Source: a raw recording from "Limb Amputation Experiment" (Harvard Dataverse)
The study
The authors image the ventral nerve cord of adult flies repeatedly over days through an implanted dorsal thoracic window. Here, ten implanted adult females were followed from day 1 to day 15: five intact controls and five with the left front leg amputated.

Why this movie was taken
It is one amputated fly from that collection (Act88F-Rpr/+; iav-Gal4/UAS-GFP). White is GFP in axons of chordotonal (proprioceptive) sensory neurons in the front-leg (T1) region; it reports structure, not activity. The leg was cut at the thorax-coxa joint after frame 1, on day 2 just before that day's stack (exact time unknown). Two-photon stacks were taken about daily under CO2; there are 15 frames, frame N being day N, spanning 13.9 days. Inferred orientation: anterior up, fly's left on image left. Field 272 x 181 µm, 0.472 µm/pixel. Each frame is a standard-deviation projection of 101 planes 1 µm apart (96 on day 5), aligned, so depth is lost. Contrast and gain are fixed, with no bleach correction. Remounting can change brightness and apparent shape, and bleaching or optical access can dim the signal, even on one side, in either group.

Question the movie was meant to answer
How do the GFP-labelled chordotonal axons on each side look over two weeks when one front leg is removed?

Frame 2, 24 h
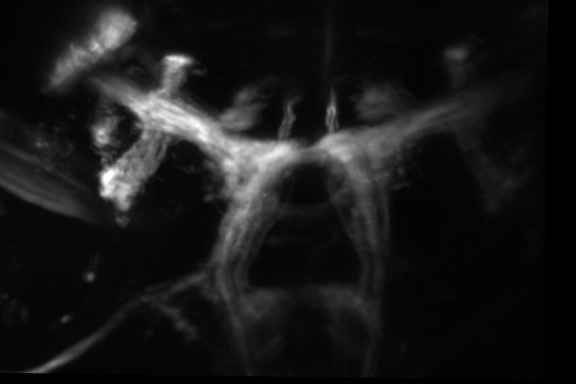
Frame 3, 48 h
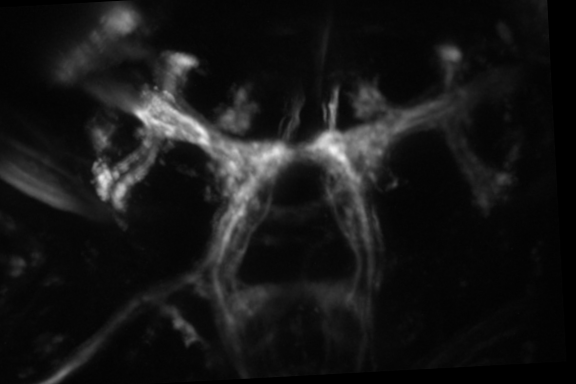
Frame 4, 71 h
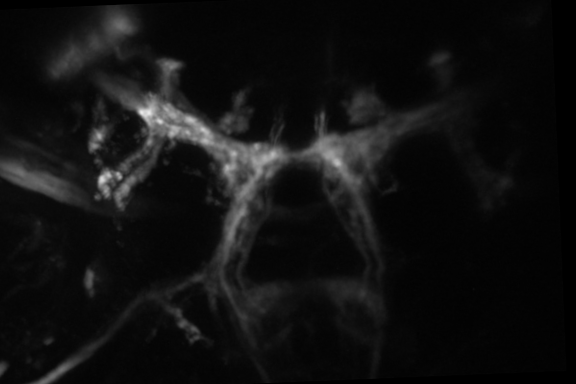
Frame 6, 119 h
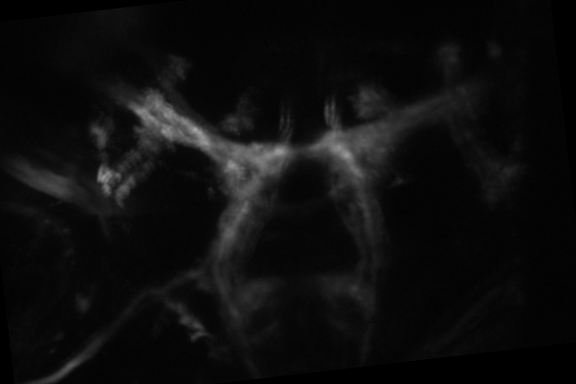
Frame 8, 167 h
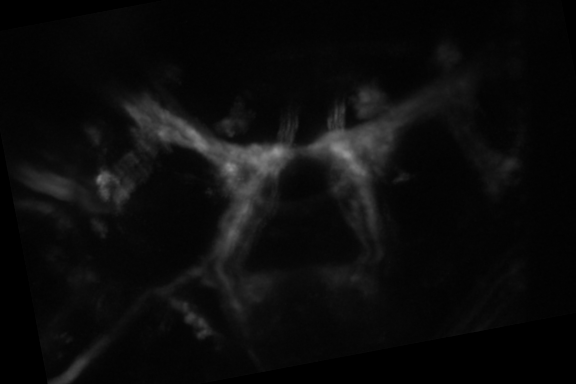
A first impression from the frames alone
The bundle of the amputated leg stays continuous for about thirteen days. Seen: the left bundle turns granular at 48-71 h and dims, but at 334 h it is still a continuous streaked tract, about three-fold brighter than the right in its outer part. Established: a leg taste axon cut the same way leaves no visible GFP in the cord at two days (PMC5565368), and wing-nerve debris clears over roughly five to ten days (PMC10227080). Inference: uncut thoracic axons share the bundle, or tightly packed debris stalls glial clearance, or some severed chordotonal axons resist degeneration. The first is the most likely, but the movie cannot choose between them.

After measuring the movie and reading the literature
A cut leg's nerve tract fades but remains
In all four flies examined, cutting off a front leg dimmed the glowing sensory tract on that side of the nerve cord, yet part of it stayed visible for two weeks; whether what remains is uncut axons, slow-to-clear debris or surviving cut axons was not tested.

First, what cannot be decided: no test of cause can be run on these movies. They show where GFP remains, not whether it lies in uncut axons, debris or surviving cut axons.

When a fly loses a leg, the sensory axons that ran from it into the nerve cord are cut off from their cell bodies and should fall apart and be removed by glia. The first reader noticed that the tract on the amputated side was still visible thirteen days later.

What is seen. A connected tract remains at frame 15. A residual tract is visible in four of four amputees; it is continuous along the whole measured path in three and broken laterally in LR4. It is also reduced: relative to the right, the inner tract fell to 0.48-0.60 of its starting ratio in four of four amputees, while both controls rose to 1.4-1.5. The fall slowed after about day 6 in all four. The lateral terminal loops fell to 2-9%, so the method detects loss where it occurs.

Two supporting details fail. The left side's greater brightness is not persistence: in its outer part it was nine times the right before the cut, and both controls share the bias. And the tract does not persist from its outer end: the root falls to 1-8%. That fall is only partly due to the cut, because the uncut right root drops too, to 8-30%; the left-to-right double ratio is nonetheless 0.08-0.28 in four amputees against 1.51 and 0.96 in two controls, near the detection floor.

Could the projection produce it? Continuity, possibly: about 100 planes are collapsed, so structures at different depths can appear joined, and tilt and access change daily. The amputee-specific loss is unlikely to arise that way.

What is inferred. Fast loss, then slower change, fits a mixture of degenerating front-leg axons and axons never cut, such as those ascending from the middle and hind legs (about 52% for the inner tract). Evidence against it: the left connective also falls, the mid tract keeps fading in LR3 and LR4, and a lateral-to-medial gradient also appears in control C4. Debris is the main rival; graininess rises in three of four amputees, not clearly in LR4. Repeating fine structure does not separate the options.

Relation to print. The source paper (PMC9411199) plots the loss to day 15 and discusses uneven loss, robust cell types and T2/T3 axons. The taste axon gone at 48 h (PMC5565368) is a different and much sparser sample. What is left as new is small: the residue can be followed to day 15, and its left-right bias predates the cut. A driver confined to front-leg neurons would decide the source. Interest is low.

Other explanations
1) Uncleared debris of cut axons: about 27%, perhaps dominant laterally. For: graininess rises in 3 of 4 amputees; blobs remain in the LR3 loop at 9%; mid tract of LR3 and LR4 keeps declining. Against: inner ratio nearly flat late; published clearance is 2 days (one taste axon) to about 10 days (wing nerve).
2) Uncut thoracic axons entering by the same nerve (the first reader's favourite): about 10%. Against: the left root falls more than the right in 4 of 4 amputees (double ratio 0.08-0.28; controls 1.51, 0.96). Weakened because the uncut right root also falls to 8-30% and late signals are near the floor, so a few surviving axons could be missed.
3) Severed axons that resist degeneration: about 7%. For: late fine structure repeats (LR3 day-to-day correlation 0.74-0.93 from f7; f7 to last 0.69, cross-fly null mean 0.32, maximum 0.47). Against: stable debris or uncut axons repeat equally; the terminals are lost.
4) Optics or projection: about 4% as the whole cause. A standard-deviation projection over about 100 planes can join structures at different depths into one apparently continuous tract, and depth coverage, tilt and access change daily. It explains the left-brighter bias, and could produce 'continuity', but not the amputee-specific loss (4 of 4 against 0 of 2). Raw stacks were not available to test continuity plane by plane.

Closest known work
Nearest: PMC9411199 (opened): same flies; reports incomplete, heterogeneous loss and proposes T2/T3 axons or robust cell types. Left as new: only that the tract can be followed to day 15 and that its left-right bias predates the cut.
PMC5565368 (opened): front leg cut near the thorax; the single Gr22c axon's GFP is gone from the cord at 48 h; material remains in draper mutants or with Wlds. Differs: one gustatory axon, fixed tissue, 2 days.
PMC10227080 (opened): wing-nerve debris gradually cleared over 2, 5 and 10 days, slower in Atg8a and Atg16 mutants. Differs: peripheral nerve and glia.
PMC12048489 (opened): front-leg FeCO connectome; 5 T1L club axons ascend to the brain. No injury; the passages read do not test T2/T3 axons in the T1 tract.
PMC10442544 (opened): review of fly axon degeneration models; passages read do not describe this case.
PMC5034330 (search abstract only): slowed glial clearance in aged fly brain.
PMC11724096 (search abstract only): severed axons normally start degenerating within a day, and survive for weeks when degeneration is blocked.

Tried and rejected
Raw left/right brightness as evidence of persistence: rejected, larger before the cut and present in controls. Root fall as clean proof that no uncut axon enters by the leg nerve: weakened, the uncut right root also falls. Lateral-medial gradient as proof of ascending axons: weakened, C4 shows it. Structure-tensor coherence as a test of intact axons: no separation of amputees from controls. Fine-structure correlation: late frames repeat, but controls do too and alignment jumps spoil LR1 and LR2. Connective as a clean T2/T3 reference: it also falls. Nine literature searches on this question and source found no other paper on persistence of cut chordotonal axons in the cord.

